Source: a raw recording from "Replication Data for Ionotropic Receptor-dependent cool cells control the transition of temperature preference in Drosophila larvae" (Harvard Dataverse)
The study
The authors examine temperature preference in early and late third-instar Drosophila larvae, and what the dorsal organ cool cells (DOCCs) contribute to it. DOCCs are three sensory neurons per side of the head, each with a cell body and a dendrite bulb.

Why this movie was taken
It is one of 21 recordings made to compare DOCC calcium at 72 and 120 h after egg laying. This live larva is 120 h (late third instar), held in PBS between slide and coverslip. Ir21a-Gal4;UAS-GCaMP6m labels the DOCCs; not all need be in view. Grey is GCaMP6m fluorescence (brighter when calcium rises) plus background, probably autofluorescence. Each frame is a maximum projection of a confocal z-stack, lightly blurred, with one fixed contrast; 0.298 µm per pixel, 89 frames 2.40 s apart, 0 to 211.2 s. Nominal protocol: about 26 °C for 0-30 s, then cooling towards 14 °C at 30-60, 90-120 and 150-180 s (about frames 13-26, 38-51, 63-76), each followed by 30 s of rewarming. The actual temperature trace is unknown and may be offset by several seconds. There is no motion correction, so movement and focus shifts can also change brightness.

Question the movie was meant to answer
Does fluorescence in the labelled cells change during the temperature cycles, and if so, when and where?

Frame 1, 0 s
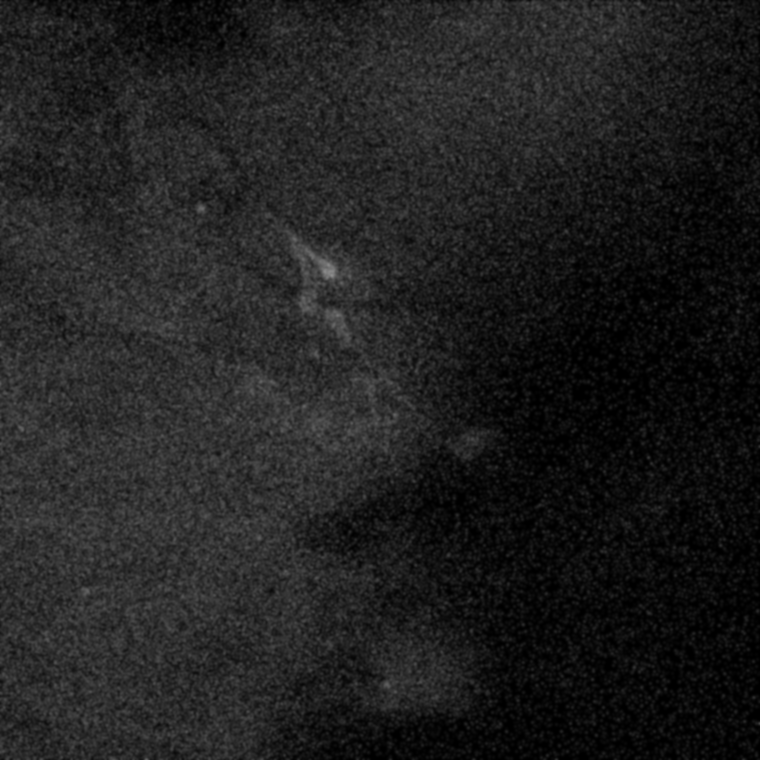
The dorsal organ cool cells are the larva's cooling sensors, three neurons on each side of the head. Each has a cell body in the dorsal organ ganglion, a dendrite ending in a bulb inside the head, and an axon running to the brain. Other work shows that their cooling response requires the ionotropic receptors Ir21a, Ir25a and Ir93a [PMC4851551, PMC5052030]: falling temperature depolarizes the cells, calcium enters, and warming quiets them. The trio is not uniform: two A-type cells respond together and early, while one B-type cell, the most anterior, responds more slowly [PMC11459462]. GCaMP6m reports the calcium, with a lag from its binding kinetics. The three cooling cycles will test whether these late third-instar neurons still respond, and whether they do so repeatedly.

Now, nominally at about 26 °C, the labelled neurons appear to be at a low-calcium baseline. GCaMP6m is only slightly above tissue background in three small bodies, probably the full trio of one side: one is brightest, a dim neighbour lies beside it, and a third lies further toward the head edge. Thin processes from the brightest cell and the neighbour converge, probably as axons heading toward the brain. A fainter patch well beyond the third cell, at the tissue edge, could be dendrite bulbs or the surface of the head. The uneven brightness may reflect expression, depth or resting calcium, so one frame cannot rank the cells' activity.

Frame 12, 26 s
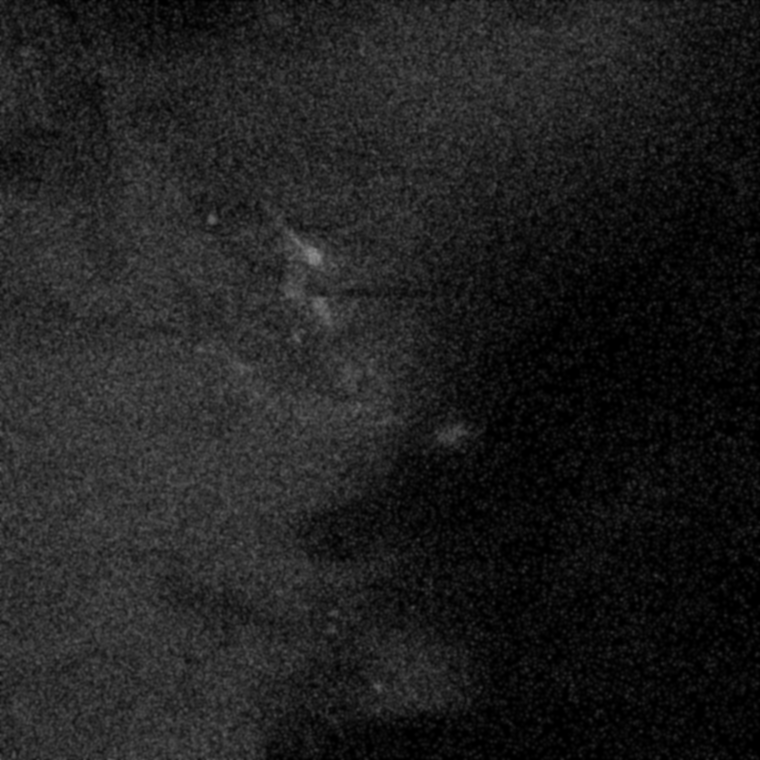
The cool cells stay near their resting calcium level through the nominal warm period, as expected if their cooling-activated current is still largely off. GCaMP6m in the brightest cell body, its dim neighbour and the third cell shows no sustained rise beyond frame-to-frame variation. This gives a usable baseline, although a low resting signal cannot show that the cells are silent.

The edge patch becomes slightly more compact and distinct from about 12–14 s. If it holds sensory endings, that could be a small early calcium rise, but focus is at least as likely: the patch and cell bodies shift together by a small amount, showing that the live head is moving. The shared shift fits their belonging to the same part of the head, without proving that they are connected. A few specks far from the cluster appear around 12–22 s and then fade; they are probably autofluorescent or mobile material crossing the imaged depth, not cool-cell activity.

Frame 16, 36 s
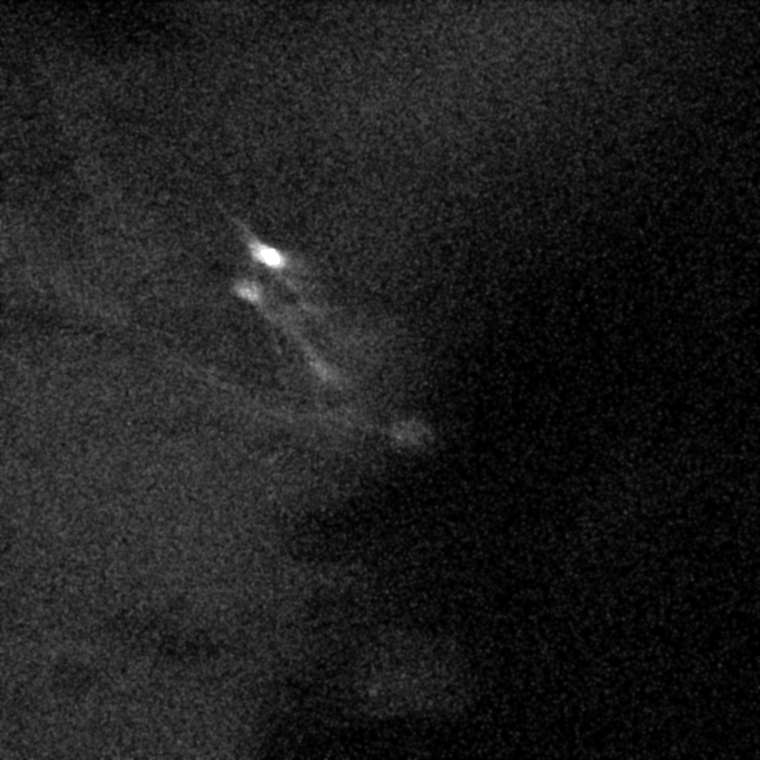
Two of the three cool cells switch into a high-calcium state near the nominal start of cooling, as expected if the cold-activated receptor current has turned on. Between 29 and 31 s, GCaMP6m jumps in the brightest cell and its neighbour together, along with their converging axons and their dendrites. The tissue background begins to dim at about 29 s, probably because the stage shifts focus as it cools, so cooling seems to start close to its nominal time. The brighter cell climbs again by 34 s, while its neighbour stays raised but gains little more. Calcium probably enters in the sensory endings and, through voltage-gated channels, across the depolarized cell, but frames 2.4 s apart cannot show where it began.

The third cell, faint but distinct at rest up to 29 s, does not brighten at 31 s, although the other two are sharp. This split fits an A-type pair firing together and a slower B-type cell, though its later state is uncertain: the head moves, and all outlines blur by 36 s. Refocusing alone explains the rise poorly, because the brighter cell strengthens even as its outline softens. The neighbour's long dendrite now ends in a swelling well short of the edge patch, so that swelling is the better candidate for a bulb, and the patch, barely brightened, is less likely to be one.

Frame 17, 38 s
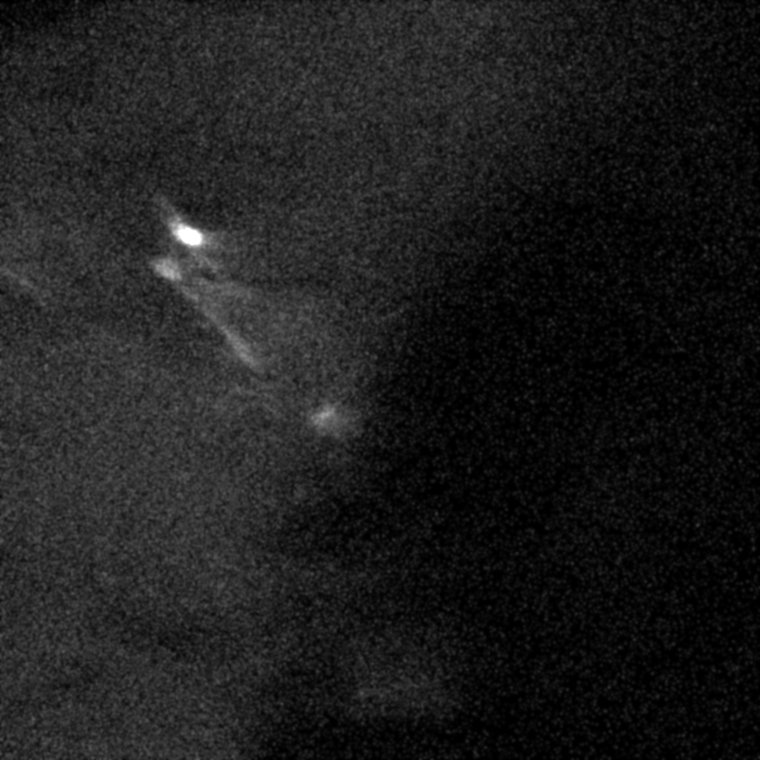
The cool cells hold their high-calcium state while the larva moves its head, so the cooling response appears to be sustained rather than a brief spike. Both cell bodies, the dendrite and the edge patch shift together by almost three cell-body lengths in 2.4 s, far faster than growth or cell migration. Muscle contraction probably pulled the organ, though whole-animal slippage is possible. GCaMP6m stays at the display ceiling in the brighter cell, so any further calcium rise there is hidden. Its neighbour remains above rest, perhaps slightly dimmer.

The neighbour's dendrite is now clearer and more continuous toward its swelling, probably because it lies better in focus. The edge patch also gains a brighter core. That could be a delayed calcium rise, but its coincidence with the movement makes refocusing more likely. Because the patch travels with the neurons, it probably belongs to the same moving head tissue, but its identity stays open.

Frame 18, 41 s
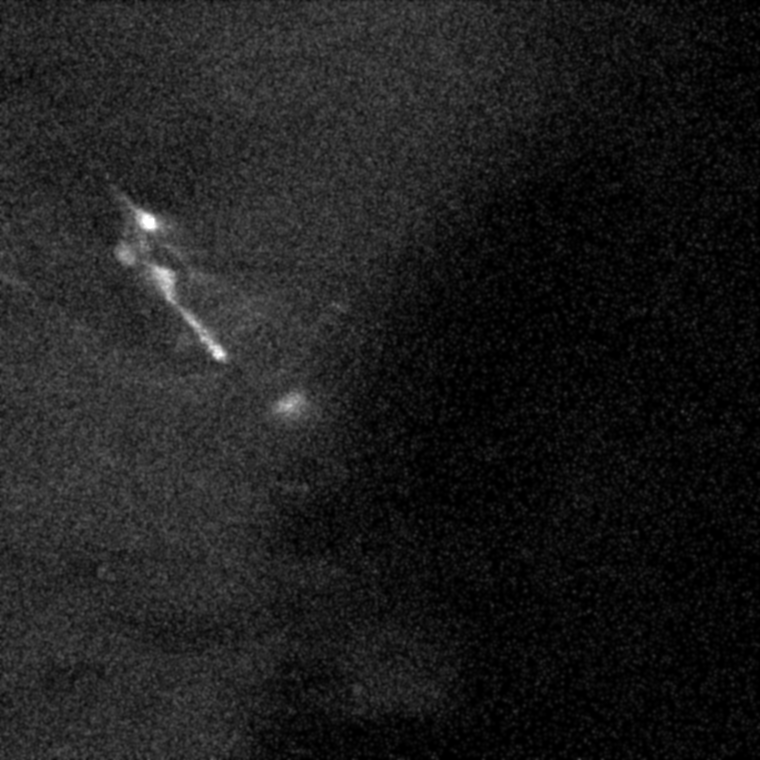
The third cool cell now joins the response, so all three neurons of this side have raised calcium. Its body, faint at rest and still dim when the other two fired at 31 s, stands out as a wedge beside the rounded neighbour and tapers into a bright, straight dendrite ending in a small swelling, probably its bulb. Its place nearest the head edge and its late response fit the B-type cool cell, which in other work is the most anterior and responds more slowly than the A-type pair [PMC11459462]. The neighbour's own dendrite, lit since 31 s, runs along almost the same path, so the two overlap here.

The cells, dendrites and edge patch again shift together, by more than a cell-body length, and everything sharpens. The third cell was smeared at 34–38 s, so its rise could have begun a few seconds earlier; what the frames show is that it was off at 31 s and on by 41 s. The brightest cell stays strongly lit while its saturated core shrinks, and the neighbour is slightly dimmer. Both could reflect focus or early decline, so the cooling response persists, now across the trio.

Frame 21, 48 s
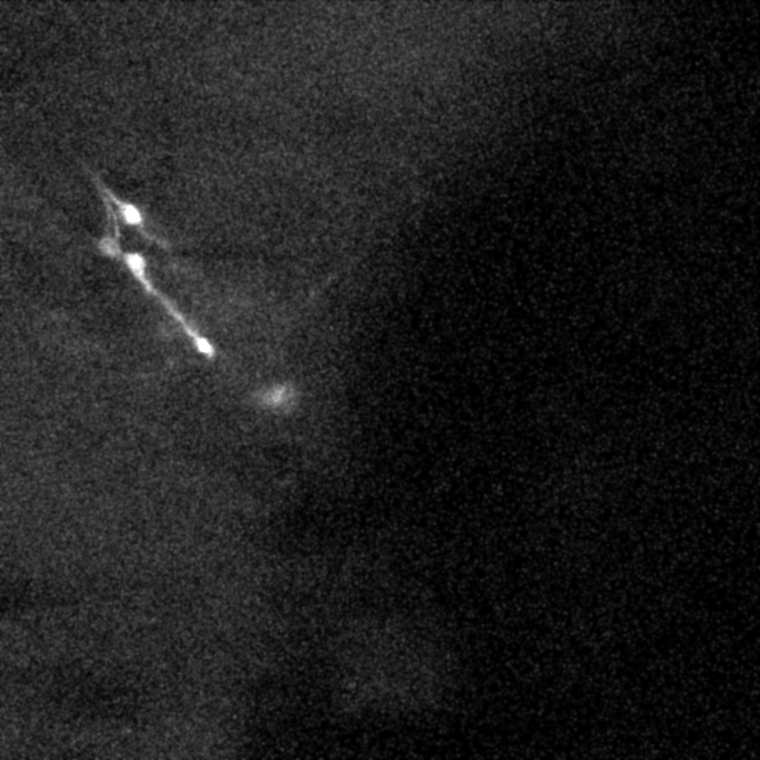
The cool cells hold calcium high through the later part of the nominal cooling phase, consistent with a sustained drive while temperature falls. In the third cell, GCaMP6m brightens sharply between 41 and 43 s in both the compact cell body and the swelling at the dendrite tip, then stays near the ceiling to 48 s. The cell sharpens in the same step, so refocusing probably adds to any real rise. The brightest cell also regains a larger saturated core, which makes the decline I considered at 41 s more likely a focus effect.

Two thin strands now run from the neighbour and third cell to join the brightest cell's process, probably as their axons, which strengthens the case for three neurons. The neighbour stays dimmer, through lower expression, depth or a weaker response.

The edge patch peaks briefly at 43 s, then fades while the two bright neurons stay lit. That mismatch favours focus, and perhaps autofluorescent surface tissue, over a calcium response.

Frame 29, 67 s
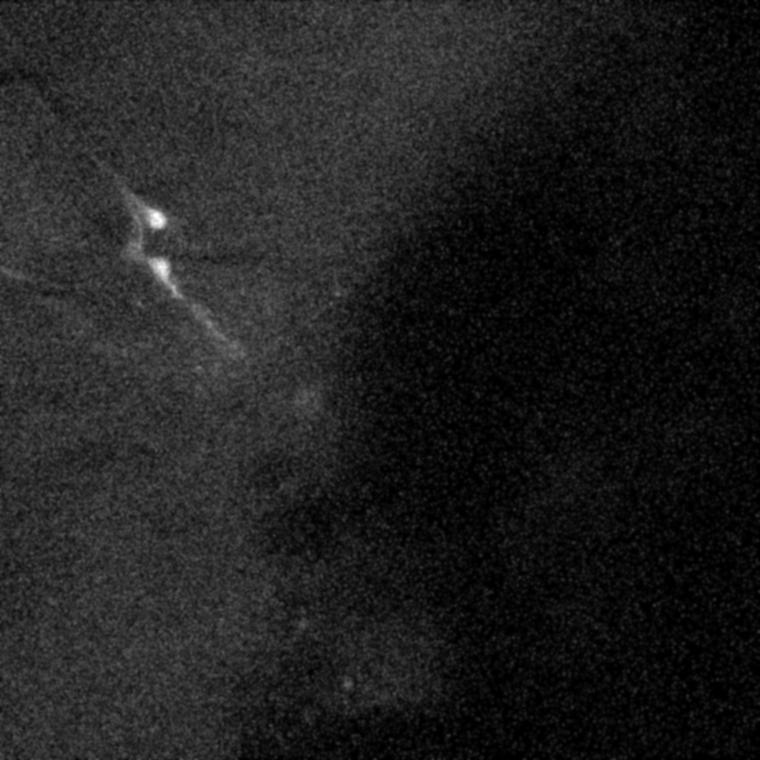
The cool cells begin to leave their high-calcium state around the nominal switch to rewarming, as expected if the cold-activated current is shutting off. GCaMP6m in the third cell's dendrite bulb weakens slightly by 55–58 s, falls sharply by 60 s and is barely distinguishable at 65 s. Its dendrite dims too, while its cell body declines more gradually. The brightest cell body loses least, though display saturation could hide an earlier fall, and the neighbour fades toward background.

A thin ending could clear calcium faster than a cell body once influx stops, which would explain the distal-to-proximal order. However, the background across most of the field brightens over the same 58–65 s, most simply a focus shift as the stage rewarms. The head also drifts by about a cell-body length after 58 s and the distal dendrite loses definition, so the tip probably leaves focus as well. That background step does suggest that rewarming starts close to its nominal time.

The edge patch brightens again at 50 s, then fades roughly alongside the bulb. This weakens my mismatch argument at 48 s, but a shared focus loss would do the same.

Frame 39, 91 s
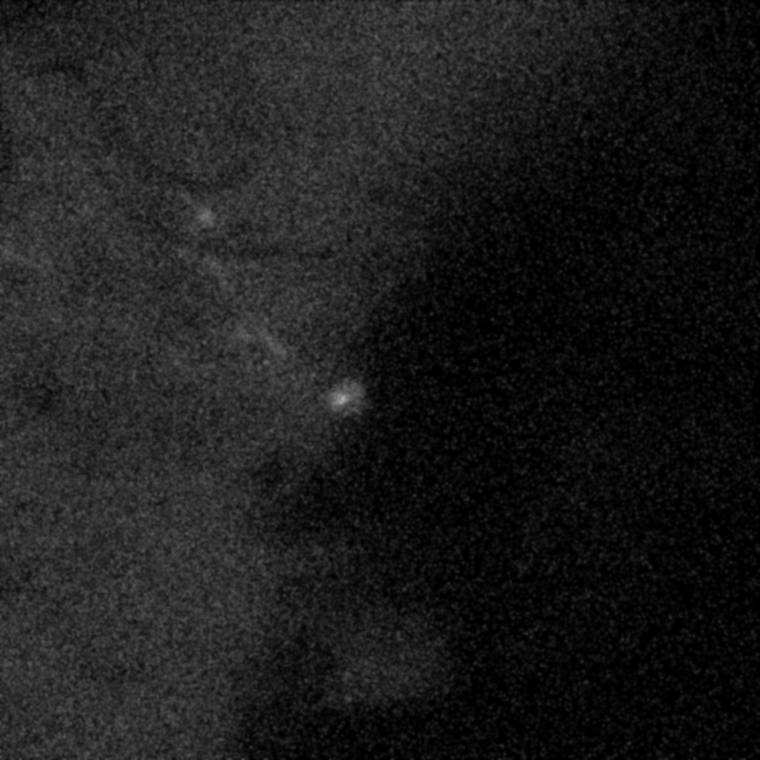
The cool cells complete their return to a low-calcium state during nominal rewarming, showing that the first cooling response is reversible. GCaMP6m falls in both bright cell bodies, fastest from about 70 to 77 s and very slightly later in the third cell, then fades slowly until they are barely above background at 86 s. Axons and dendrite fade with them. The organ drifts by about 14 µm between 67 and 74 s, so focus may contribute to the steep part, but the cells keep fading after the drift stops. The cold-activated drive has probably closed, and calcium is being cleared, with the indicator's slow release stretching the tail. The first cell and the neighbour settle clearly below their starting signal, at roughly half of it, so rewarming may hold calcium under its initial rest.

At 89–91 s, near the second nominal cooling onset, most of the background dims again, as it did at about 29 s, so cooling has probably restarted on time. In the same step the edge patch gains a bright core and a distal dendrite segment reappears, while the cell bodies barely change. A thermal focus shift explains all of these together better than an early calcium rise in the sensory endings.

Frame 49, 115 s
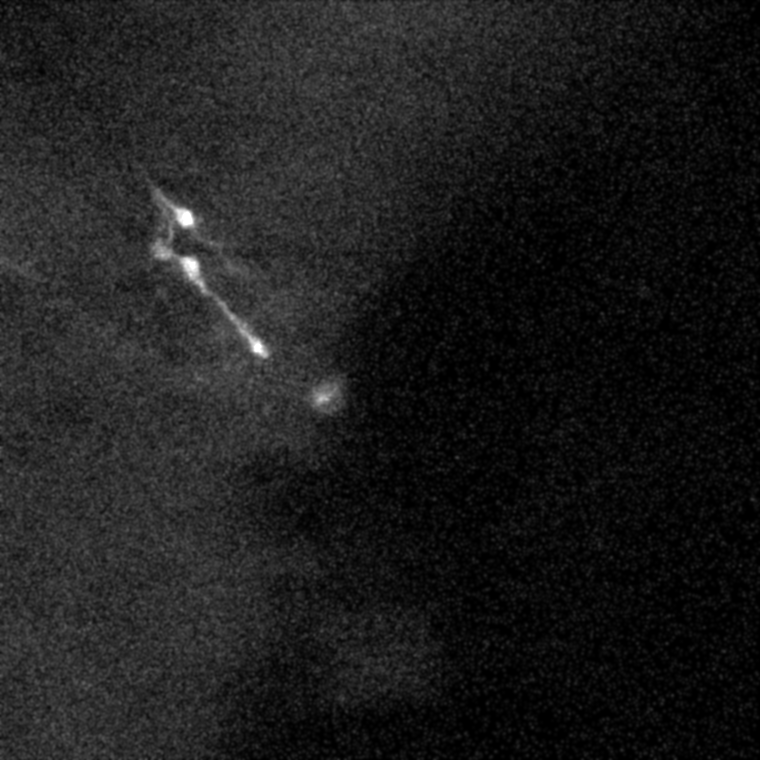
The cool cells fire up a second time, so the calcium response in this late third-instar larva is repeatable. GCaMP6m stays low until 96 s. By 98 s the brightest cell, its neighbour and their axons have risen together, and by 103 s the third cell and its dendrite bulb are near the display ceiling. All three then hold to 115 s, with the neighbour again weakest, as expected if cooling reopens the receptor current and keeps it on.

The third cell again appears last. At 101 s its body is only slightly raised while the other two are bright and sharp, so the delay of about 3 s is probably real. It supports an early A-type pair and a slower B-type cell, which in other work needs a colder temperature to fire during a ramp [PMC11459462].

Onset falls about 8 s after the background dimmed at 89–91 s, whereas in the first cycle the two nearly coincided. A late-starting cycle is therefore unlikely. The early pair must cross threshold later, perhaps because the tissue starts warmer, or because the cells start from lower calcium or have adapted.

The edge patch dims as the neurons switch on and recovers only later, which again argues against its being their sensory endings. The swelling on the third cell's dendrite is the firmer bulb.

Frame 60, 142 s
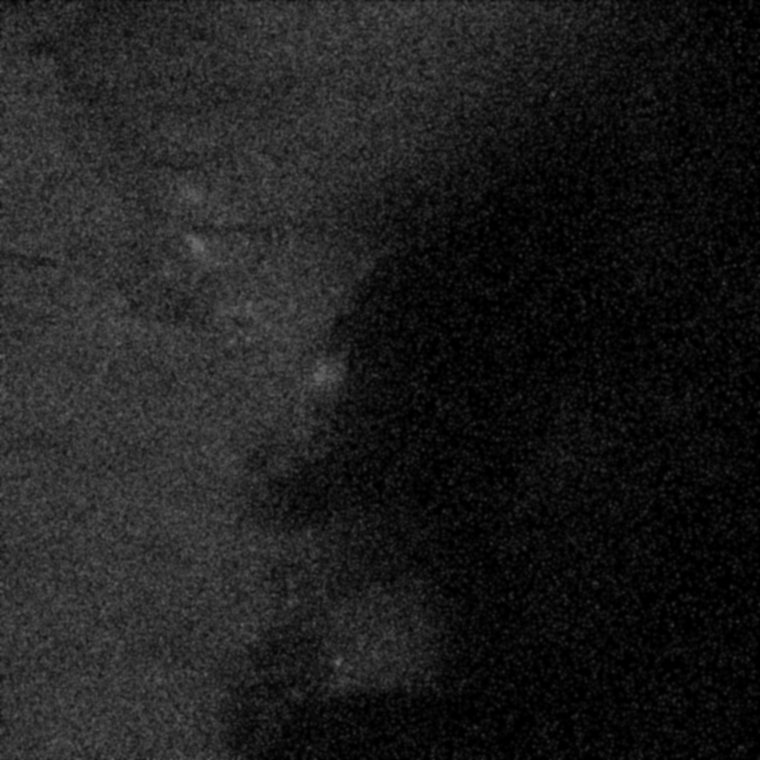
The cool cells shut down a second time during nominal rewarming, so both the rise and the fall of calcium are repeatable at this age. The third cell's dendrite bulb dims by 120 s and is almost lost by 125 s, while its cell body stays bright. The first cell and the neighbour then fade with their axons, mostly between 122 and 132 s. The third cell body falls last, from 130 to 137 s, and at 142 s two bodies remain barely above background. Probably the cold-activated current closes and calcium is pumped out.

The bulb fades at the same phase as in the first cycle, but again exactly as the tissue background brightens and the edge patch dims, and the organ drifts by about a cell-body length. Distal-first clearance and temperature-linked defocus would both repeat in this way, so the bulb's timing stays open. The cell-body order is firmer: the third cell trails the first by about 4 s, against about 1 s in the first cycle, while the two early cells again act as a pair. A slower switch-on and a slower switch-off fit a distinct type of cool cell, although the ceiling on the first cell's brightness makes its exact fall uncertain.

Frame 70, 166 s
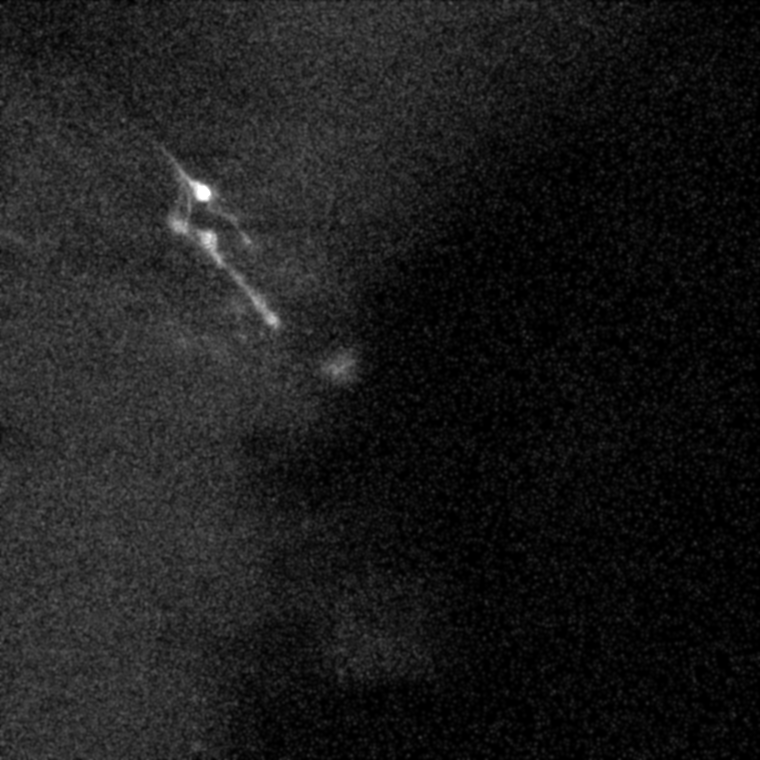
The cool cells respond to a third nominal cooling phase, so the calcium switch survives two rounds of shutdown. All stay near rest through 161 s; at 163 s the first cell and its neighbour rise together with their axons and dendrites, and by 166 s the third cell and its bulb have followed, with the first cell at the display ceiling. The third cell is therefore last again, by about one frame, which strengthens the split between an early pair and a slower cell. No large shift accompanies the rise, so refocusing alone is unlikely.

The background across much of the field dims at 149–151 s, which suggests that cooling began on time. The early pair now fires about 12 s after nominal cooling, against about 0 and 8 s before, whereas the third cell's delay has changed much less. A shift in the start of the cycle cannot explain this; a warmer starting point, shallower cooling, or adaptation of the early pair could. Their resting signal before this cycle is again well below that at the start of the recording.

The edge patch and a faint distal dendrite segment again brighten beforehand, from 149 s, in step with the background, and the patch dims slightly as the neurons switch on. This repeat favours tissue movement or focus over cool-cell calcium.

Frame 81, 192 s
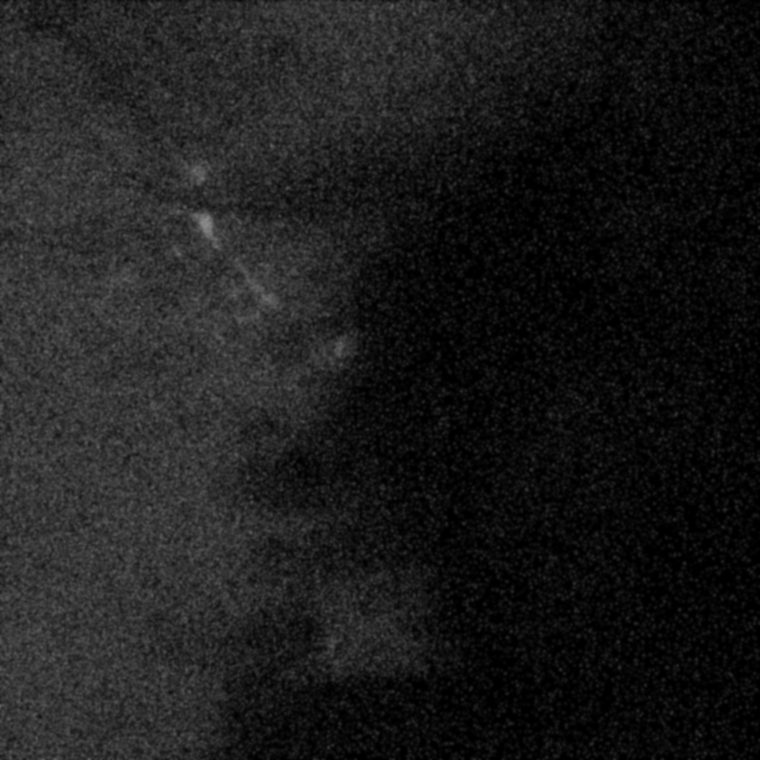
The cool cells shut down a third time after a plateau held to about 180 s, so calcium again falls around nominal rewarming. The third cell's bulb dims by 182 s while its body is at its brightest of this cycle; a thin process from the first cell, probably its dendrite, vanishes at about the same time. This distal-first loss now appears in two cells, which favours fast clearance in thin endings, although the tissue background brightens and the edge patch dims in the same step, so defocus may contribute. The first cell and neighbour drop sharply by 187 s, and the third body follows by 192 s, about 4 s behind, last as in both earlier cycles. The patch partly recovers at 192 s while the bodies keep fading, so real calcium clearance is likely.

The main fall of the early pair has come progressively earlier after nominal rewarming, while their onset has come later: the first cell is up for about 43, 31 and then 24 s. The background steps at each nominal switch argue against a drifting cycle. Incomplete cooling, overshooting rewarming, adaptation or weaker receptor drive could shorten the response, but without the temperature trace they cannot be separated.

